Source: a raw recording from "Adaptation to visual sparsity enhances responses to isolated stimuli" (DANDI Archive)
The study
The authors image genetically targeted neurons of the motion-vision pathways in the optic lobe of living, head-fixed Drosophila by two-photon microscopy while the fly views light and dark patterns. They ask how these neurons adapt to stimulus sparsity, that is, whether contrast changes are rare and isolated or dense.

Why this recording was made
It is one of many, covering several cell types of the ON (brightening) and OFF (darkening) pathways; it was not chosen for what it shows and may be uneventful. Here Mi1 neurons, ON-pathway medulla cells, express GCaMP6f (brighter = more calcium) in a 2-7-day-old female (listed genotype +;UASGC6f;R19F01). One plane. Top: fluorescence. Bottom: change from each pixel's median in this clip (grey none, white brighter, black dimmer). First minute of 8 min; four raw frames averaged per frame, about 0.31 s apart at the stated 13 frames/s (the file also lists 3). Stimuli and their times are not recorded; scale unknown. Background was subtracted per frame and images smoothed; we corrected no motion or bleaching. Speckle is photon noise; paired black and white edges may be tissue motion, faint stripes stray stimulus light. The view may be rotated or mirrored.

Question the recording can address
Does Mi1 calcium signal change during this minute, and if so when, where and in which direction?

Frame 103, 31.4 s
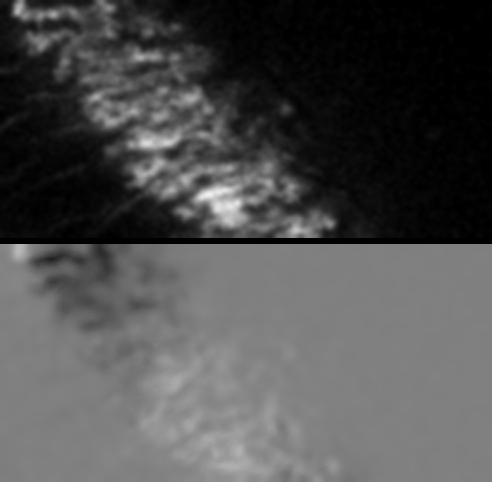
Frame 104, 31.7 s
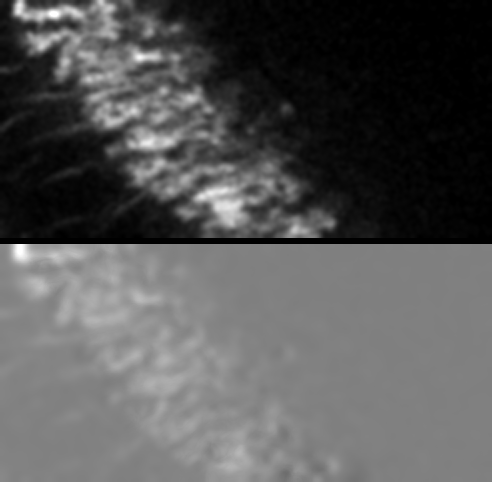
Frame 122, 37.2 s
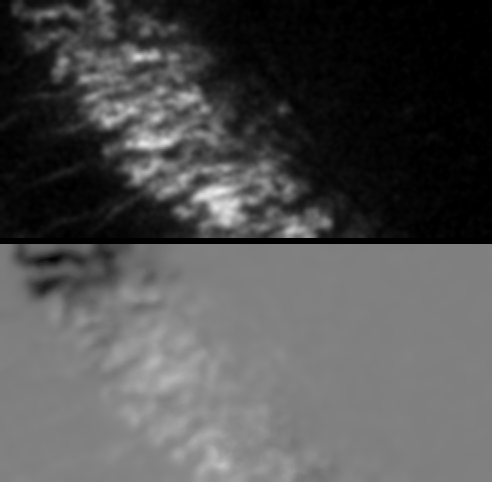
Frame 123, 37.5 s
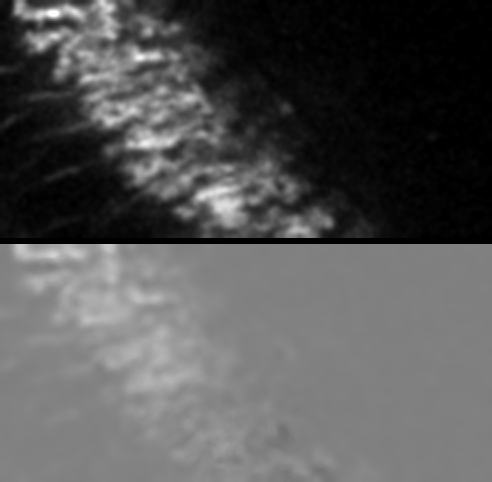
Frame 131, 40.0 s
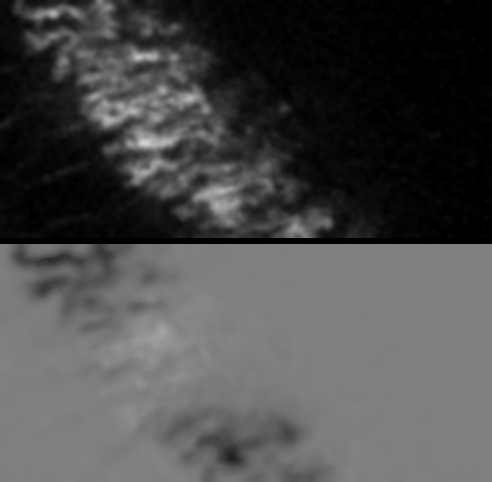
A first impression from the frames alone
Evoked rises briefly erase regional low states instead of riding on them proportionally. Seen: thick branches go from about half their median to above it in one frame at 31.7 and 37.5 s, but rise only about 40-50% when starting near or above median (49.8-50.2, 56.0 s). Middle columns at about 60% of median reach about median at 56.3 s, then sink back into the same dark pattern by 57.2 s. Inference: simple attenuation by defocus should scale down the peak as well as the baseline, so a common ceiling fits low resting calcium with a normal peak. The competing reading is that tissue snaps back into focus at each stimulus; branch patterns do shift in some of these steps. This weakens, but does not exclude, the focal-offset explanation favoured in the notes.

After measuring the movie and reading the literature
Visual events briefly override dim patches in fly neurons
In one fly, patches of light-sensitive Mi1 neurons stayed dim for seconds; in 111 of 184 cases a visual event lifted a dim patch back to its usual brightness or above, and in 136 of 184 cases the patch was dim again about three seconds later.

No red marker, stimulus log or z-stack exists for this clip, so the cause of the dim states is untested, and the claim covers one fly.

Mi1 cells carry brightening signals through the fly medulla. Here their GCaMP6f signal shows brief rises about every six seconds on top of regional dim states lasting many seconds. The first reader's steps are real: thick branches go from about half their median to 1.26 at frames 104 and 123, but rise only 43-49% from near median, and middle columns at about 0.55 touch 1.0 at 184 before sinking again.

Rises do not scale with baseline: the log slope is below 1 in 81 of 81 regions, while the same measure between events gives 0.92. Of 184 low region-events, 111 reach their median, and 136 are low again about three seconds later. The stronger statement, a common ceiling, fails. In the first five events 69 of 75 low regions come within 10% of the high regions' peak, but only 8 of 109 do in the last three; events 144 and 163 are simply additive. Part of the apparent ceiling comes from dividing by the clip median: a 10th-percentile baseline raises the near-zero slopes to 0.55-0.93.

The rises are probably visual. A second Mi1 fly has them at the same times, with the same alternating order along the layer, as a sweeping edge would give (inferred).

Focus is unlikely for the top branches: from 103 to 104 they double while the bottom is unchanged, without displacement, and texture stays within the low-state null. That test is only moderately sensitive, since a 3-pixel blur would pass it; the local doubling without displacement carries more weight. For middle and bottom columns at 163-184, the measurements go against a clean calcium reading: texture falls below null and the field shifts.

The simplest account is ordinary. The second fly peaks at two to almost five times its median, this one at 1.2-1.6. So this fly's high state may be the abnormal one, with raised tonic calcium leaving little headroom and low patches nearer normal rest. The second fly's rises are also non-proportional (log slope 0.20), so that feature alone is expected of any added response.

Long regional lows were absent from the two other Mi1 movies. The nearest paper opened, PMC13211874, shows Mi1 transients and plateaus; PMC6079023 shows Mi1 calcium falling below rest and dependence on resting calcium. What remains new is the bounded, seconds-long low state in one fly. The source abstract does not mention it; the full paper could not be opened.

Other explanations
1. Tissue snapping back into focus. Top at 104 and 123: about 7%; zero or uniform displacement, while brightness doubles only locally. Middle/bottom at 163-184: about 35%; shifts of 1-3 display pixels coincide with texture change below null, and averaging seven low frames does not restore it. Unequal calcium change among processes would also do this.

2. Moving shadow or attenuation, about 5%. It would scale peaks with baseline; log slope is below 1 in 81 of 81 ROIs.

3. Lows caused by the visual scene (adaptation or sustained inhibition), about 20%. The second fly, with the same event times, lacks the regional lows, but its receptive fields may differ.

4. Preparation state: chronically high calcium with patchy recovery, about 30% as the cause of the high state. Fits the small relative rises and the wandering boundary. Not tested.

5. Regression to the mean: rejected (between-event slopes 0.92-0.94).

6. Display saturation: rejected.

7. Processing. Four-frame averaging blunts brief peaks and cannot create rises in one region with none in another. Dividing by the clip median can and partly does create the apparent common ceiling across ROIs; it cannot change within-ROI log slopes. Per-frame background subtraction removes one number per frame, so cannot make regional lows. The clip is the first of 8 minutes, so early settling may be over-represented.

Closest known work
PMC13211874 (passages opened), nearest: Mi1 GCaMP6f gives a transient then a sustained plateau to light flashes; blocking C2 feedback raises the peak. Same cell and indicator; in the passages read, no regional low states and no peak-against-baseline test.

PMC6079023 (passages opened): Mi1 calcium can fall below rest, and indicator response size depends on resting calcium relative to Kd. Supports low tonic states and compression; the fall there is optogenetically driven.

PMC7485980 (passages opened): serotonin, via 5-HT2B, is inferred to raise calcium gradually in L2. Baseline drift in another visual cell type, drug-driven.

PMC5971207 (passages opened): stimulus onset quenches ongoing variability in mammalian cortex. Same general form; different animal, signal and timescale.

PMC6858466, PMC6527544: title and opening only, same theme.

Left as new: only the occurrence, in one fly, of bounded Mi1 low states lasting seconds that events override.

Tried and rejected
- Fixed common ceiling: rejected as a rule. Events 144 and 163 have slopes of about 1; near-zero slopes elsewhere depend on normalisation; top bands reached about 1.6 earlier.
- Proportional scaling: rejected, 81 of 81 ROIs below a log slope of 1.
- Quenching of spatial spread as a general result: band CV falls at 104 (0.24 -> 0.03) but not at 144 (0.22 -> 0.25), and little under 10th-percentile normalisation at 15 and 144-183.
- Regional lows in the two other Mi1 movies: not found.
- Thin left fibres and bright spot as motion-only controls: unusable, since they carry signal.
- Whole-frame registration as evidence of motion: biased by regional dimming; local windows used instead.

